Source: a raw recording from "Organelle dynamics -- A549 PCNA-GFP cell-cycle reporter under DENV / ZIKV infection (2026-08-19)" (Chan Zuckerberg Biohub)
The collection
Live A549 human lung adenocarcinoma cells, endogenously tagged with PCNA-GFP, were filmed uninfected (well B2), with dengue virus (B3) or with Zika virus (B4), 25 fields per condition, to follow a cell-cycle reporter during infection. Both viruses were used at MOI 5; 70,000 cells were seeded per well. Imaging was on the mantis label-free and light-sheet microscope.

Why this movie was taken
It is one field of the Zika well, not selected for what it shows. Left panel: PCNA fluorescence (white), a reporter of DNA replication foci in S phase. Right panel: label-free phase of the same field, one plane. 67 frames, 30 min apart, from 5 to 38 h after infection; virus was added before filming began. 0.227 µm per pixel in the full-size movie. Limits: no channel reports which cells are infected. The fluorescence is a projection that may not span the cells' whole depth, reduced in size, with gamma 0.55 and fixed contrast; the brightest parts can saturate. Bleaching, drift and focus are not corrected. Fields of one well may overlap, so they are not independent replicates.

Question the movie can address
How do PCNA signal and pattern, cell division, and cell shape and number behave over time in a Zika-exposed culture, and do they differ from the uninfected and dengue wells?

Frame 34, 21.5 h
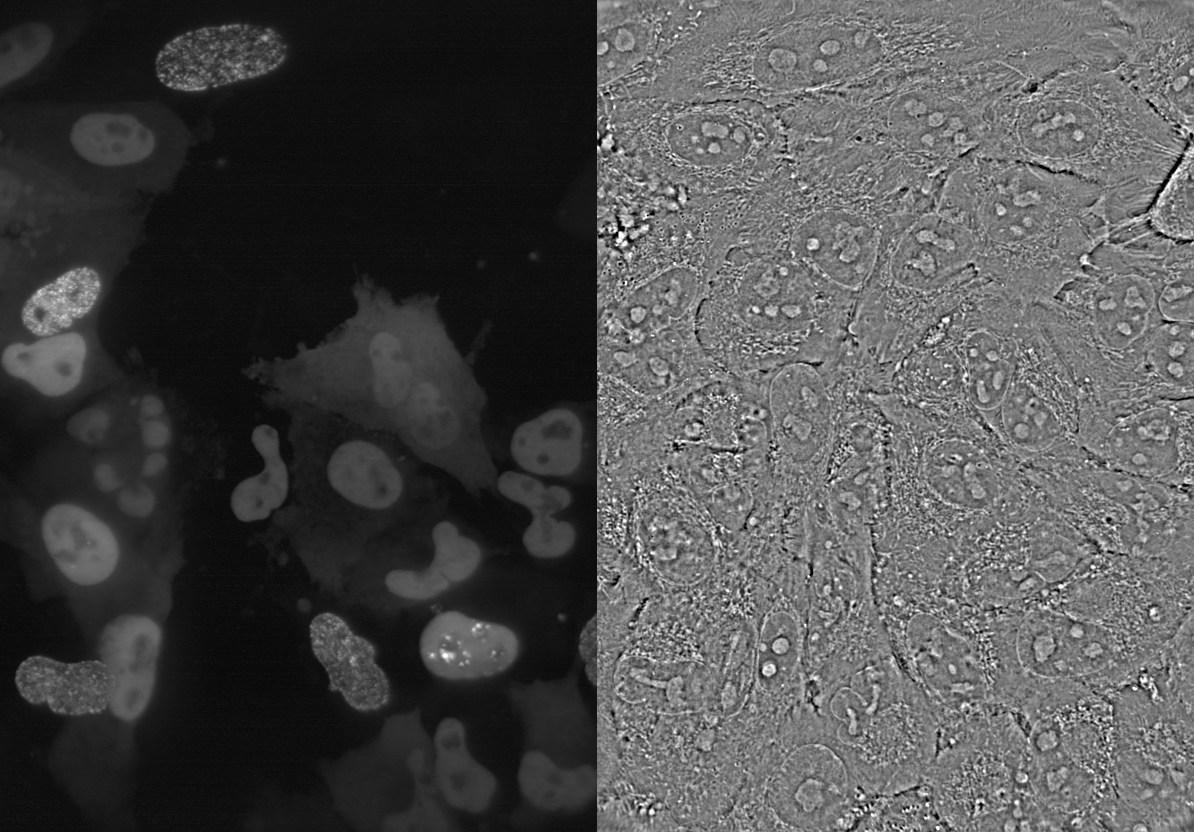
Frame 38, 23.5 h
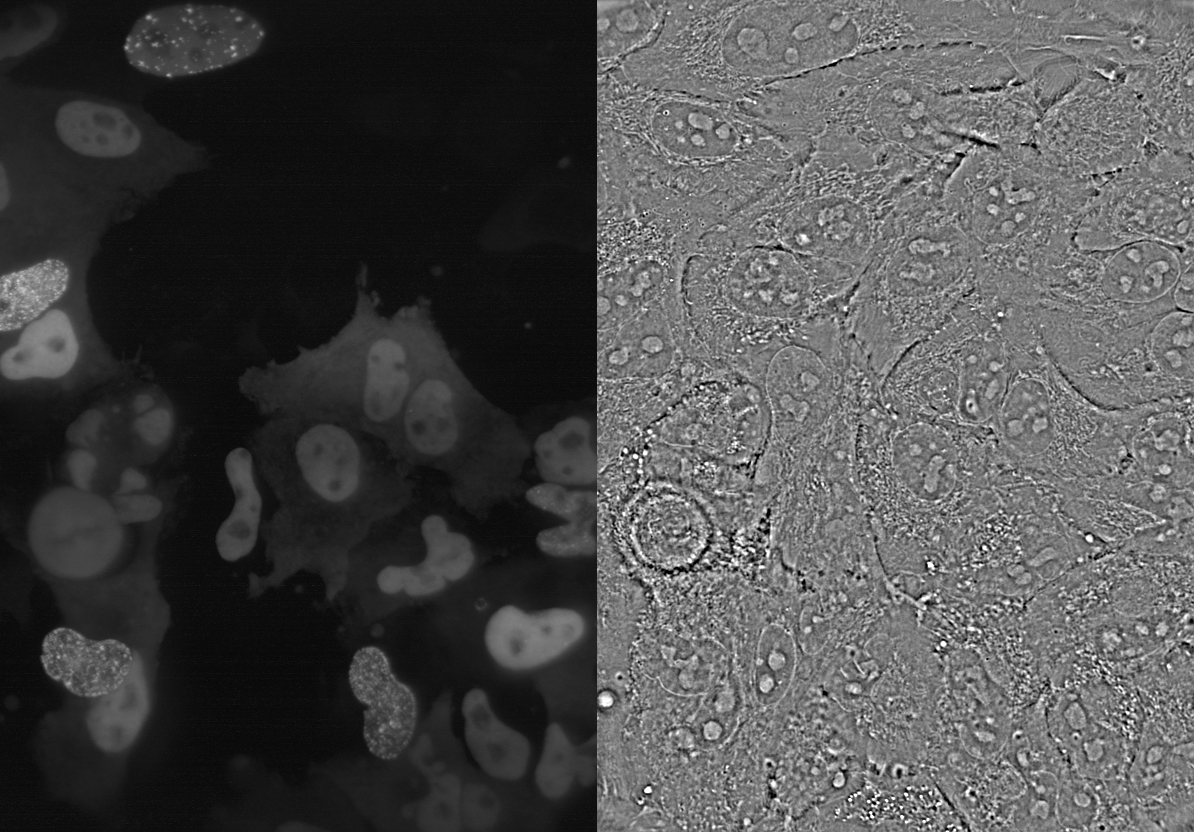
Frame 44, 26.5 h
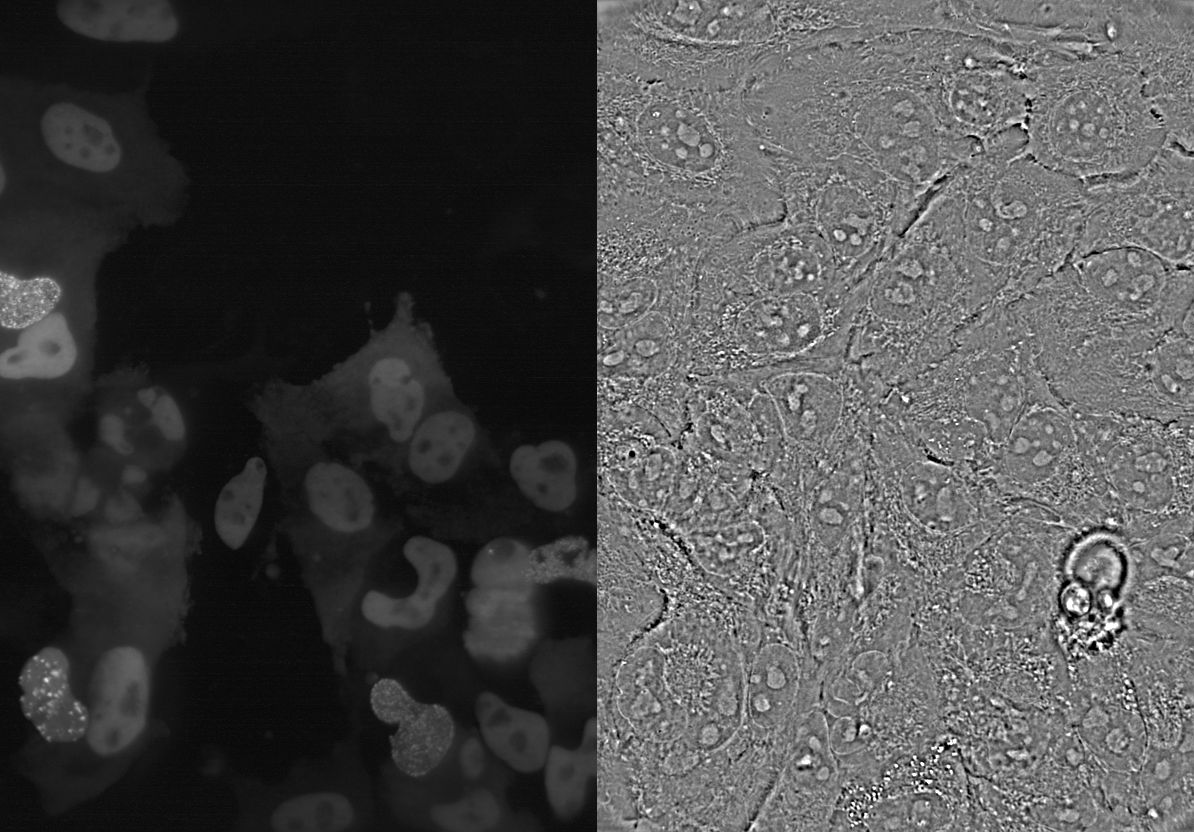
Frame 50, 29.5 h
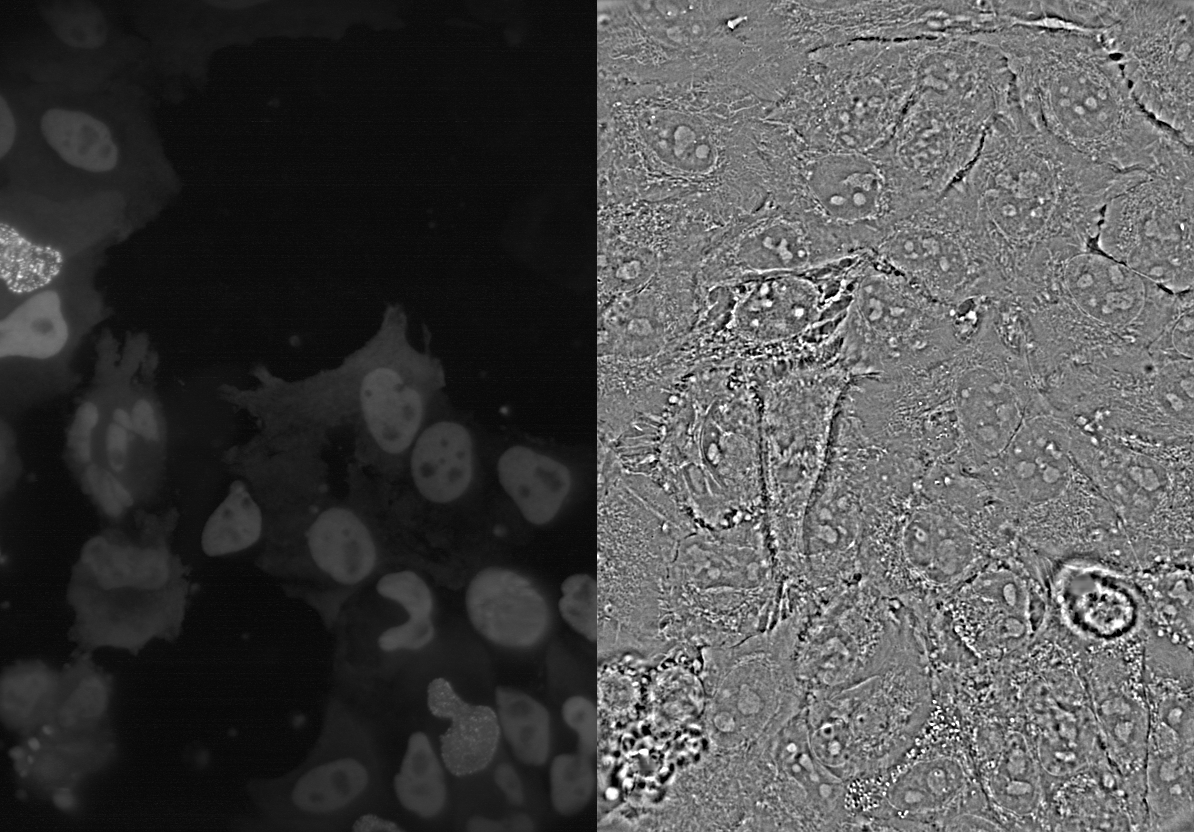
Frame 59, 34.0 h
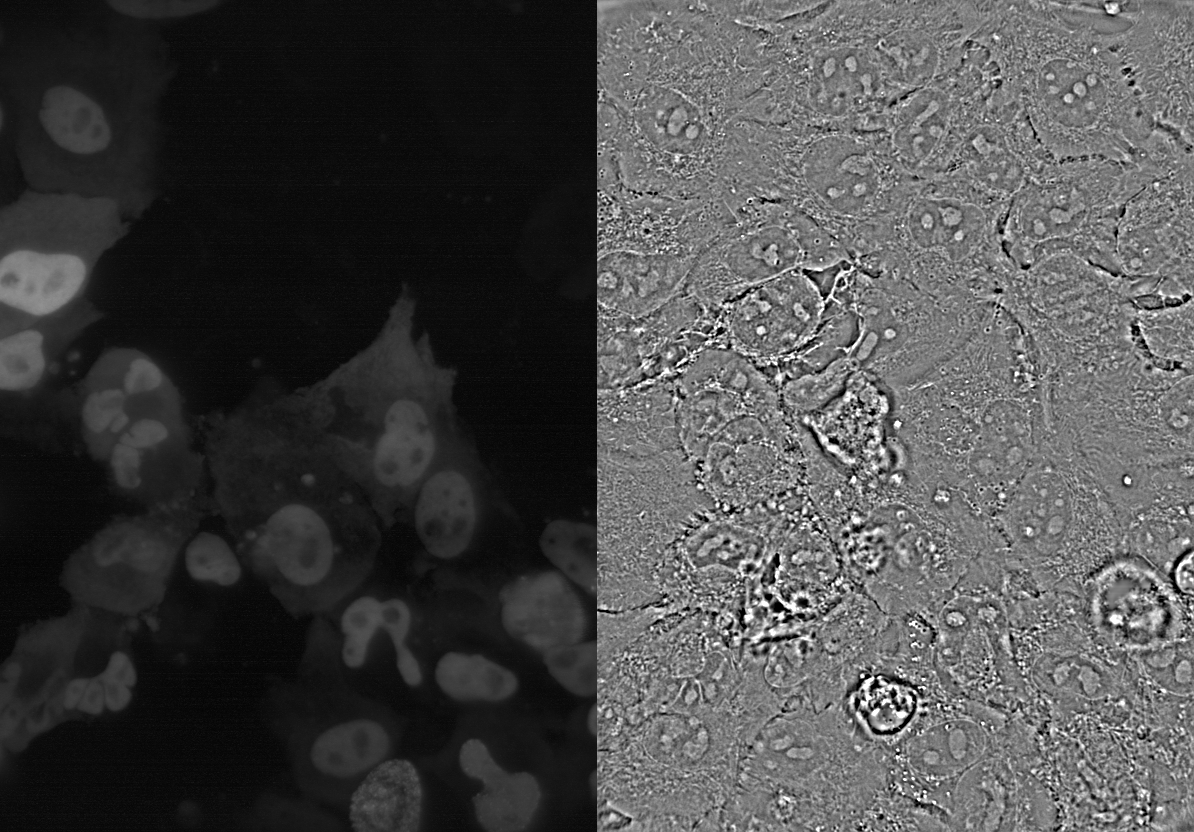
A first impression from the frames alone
Rounded PCNA-poor zone in the cytoplasm beside concave nuclei. From about 24.5 h the multinucleated cell's nuclei surround a PCNA-poor centre. At 29.5 to 31 h the lobed daughter has a smooth oval zone, darker than the surrounding cytoplasm, pressed against the concave side of its nucleus. At 31 to 32 h the multinucleated cell also shows a rounded dark area at one side of its cytoplasm. Something there excludes diffuse PCNA and may be shaping the nuclei. In other work, Zika remodels ER and cytoskeleton beside the nucleus, so free PCNA-GFP could act as a negative stain for a viral factory. A vacuole, a large centrosome-Golgi region left by the faulty mitosis, or a thin part of the cell would look similar. The notes discuss nuclear shape but not this cytoplasmic compartment.

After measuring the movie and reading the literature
Dark pocket beside dented nuclei in Zika well
In about a dozen cells of one Zika-exposed well, diffuse PCNA-GFP is partly excluded from a rounded patch of cytoplasm, often granular and lying against a dented nucleus, which resembles the replication compartment already described for Zika, although nothing in the movie marks the virus.

The test that would decide this, staining virus in the same cells, cannot be run, and an automatic per-nucleus test did not confirm that the pattern is special to Zika. With that said first, the observation holds. The lobed daughter has a rounded patch of cytoplasm in the concavity of its nucleus that is dimmer in PCNA-GFP than the cytoplasm beyond it. After undoing the display gamma, signal falls to a true minimum and rises again (about 56, 16, 50 at frame 50), and a detector finds it in most frames from 49 to 66. The multinucleated neighbour has a shallower dim centre between its nuclei from about 20 h. The horseshoe nucleus is insecure.

The clearest example is in another Zika field, B4_0109. One cell divides at frames 12-13; both daughters' nuclei become concave within hours, and each later has a dim zone for over 12 h. Vacuoles then open beside the zones: darker in GFP and smooth in phase, whereas the zone is grey and granular. So, in these two cells, the zone is not a vacuole. A projection may miss depth and could deepen such a patch; a stable bounded oval beside the nucleus argues against this but no z-stack excludes it.

Among shuffled candidates, 20 of 119 from three Zika fields were definite zones, against 0 of 22 uninfected and 0 of 10 dengue. The 20 are about 13-14 cells of one well, and four may be gaps between cells. About 5-10 control calls would be expected at equal rates, so the contrast is suggestive only. The automatic measure was positive in 189 of 261 Zika, 35 of 109 uninfected and 6 of 22 dengue views; it missed both known positives, and its control hits show no clear oval, so it neither supports nor settles the case.

The structure closely matches published work. Zika gathers ER into a toroid or sphere beside the nucleus by 24 h, with the nucleus bean-shaped beside it and dengue slower (PMC8699624); in A549 its replication vesicles gather on one side of the nucleus (PMC13288479); live imaging shows compartments converging there (PMC10754076). That a membrane-packed region would exclude part of a soluble protein is inference. I put the replication compartment at about 68%, with a non-viral centrosome-Golgi mass after division the main rival.

The compartment and its dented nucleus are already known. What is left as new is the view: diffuse PCNA as a live negative stain after division, in very few cells. Whether the zone dents the nucleus is untested.

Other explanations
Non-viral centrosome-Golgi or aggresome mass after division (18%). For: the sister and multinucleated cells acquire zones after mitosis, and the Zika compartment forms at the same place. Against: no definite zone in controls. But controls offered few concave nuclei (solidity below 0.9 in 6 uninfected and 8 dengue nucleus-views), so 'dented without Zika' is nearly untested. 
Vacuole (4%). Against: direct comparison with vacuoles in 2 cells. It is not excluded in every other cell. 
Locally thin cytoplasm or projection geometry (8%). The archive's projection may miss part of the cell's depth and could make or deepen a dim patch; no z-stack was available. Against: a bounded oval beside the nucleus that persists while cells change shape. 
Gaps between cells (2% for the main case, plausible for 4 of 20 calls). 
Control imbalance. With the Zika hit rate per candidate, about 5 definite calls would be expected among 32 control candidates; by visible-cytoplasm area, about 10. Neither counts independent cells. 
Result against specificity: an automatic perinuclear-deficit measure was positive in 189 of 261 Zika, 35 of 109 uninfected and 6 of 22 dengue nucleus-views, and already in 61 of 95 Zika views before f24. However, it returned neither known positive (lobed daughter, B4_0109 pair), so it is not a valid test; the 41 control positives on view show ordinary uneven or neighbouring cytoplasm with no clear bounded oval (not blind).

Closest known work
NEAREST, PMC8699624 (opened at passages): in SNB19 cells Zika condenses ER into a toroidal or spherical juxtanuclear viroplasm at the centrosome; mature in 23% of infected cells at 12 h and 79% at 24 h; nucleus 'typically distorted into a concave bean-like shape'; DENV2 similar but slower. Same: position, shape, concave nucleus, timing. Differs: marked virus and ER, another cell line, no cytosolic negative stain.
PMC13288479 (opened at passages): Zika and West Nile replication vesicles cluster on one side of the nucleus in A549, with a vimentin cage. Same cell line; no live PCNA.
PMC10754076 (opened at passages): live imaging of labelled Zika compartments merging and converging beside the nucleus. No cytosol exclusion in passages read.
PMC13517270 (opened at passages): NS3 alone makes a similar juxtanuclear compartment.
PMC8435300 (abstract only): EM tomography of Zika factories. PMC11647624 (abstract only): without virus, vimentin accumulates at the concave side of misshapen nuclei, a non-viral rival.
Left as new: only diffuse PCNA-GFP as an unplanned live negative stain, followed after division in 2 sister cells and one multinucleated cell.

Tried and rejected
Per-nucleus automatic deficit: failed its positive controls and was positive in 32% of uninfected views; rejected, but reported because it does not support Zika-only occurrence. 
Second shuffled scoring on 120 nuclei (48 Zika, 36 uninfected, 36 dengue): mostly saturated display; 4 calls, all B4_0109; too insensitive. 
Raw basin counts: mostly nucleoli and present in every well (main 536, B4_0049 882, B4_0109 666, uninfected 316 and 315, dengue 324); not used. 
Weak calls: 15 Zika, 1 dengue at f16, one Zika as early as f10; not counted. 
Nuclear solidity (median 0.88-0.91 Zika, 0.97 uninfected, 0.95 dengue): merged nuclei and debris included; not used as proof. 
Phase standard deviation in hand-placed spots (zone 36-43, vacuole 12-32): supportive only. 
Scoring was shuffled and unlabelled but not fully blind, since I had seen overview frames and knew the Zika examples.

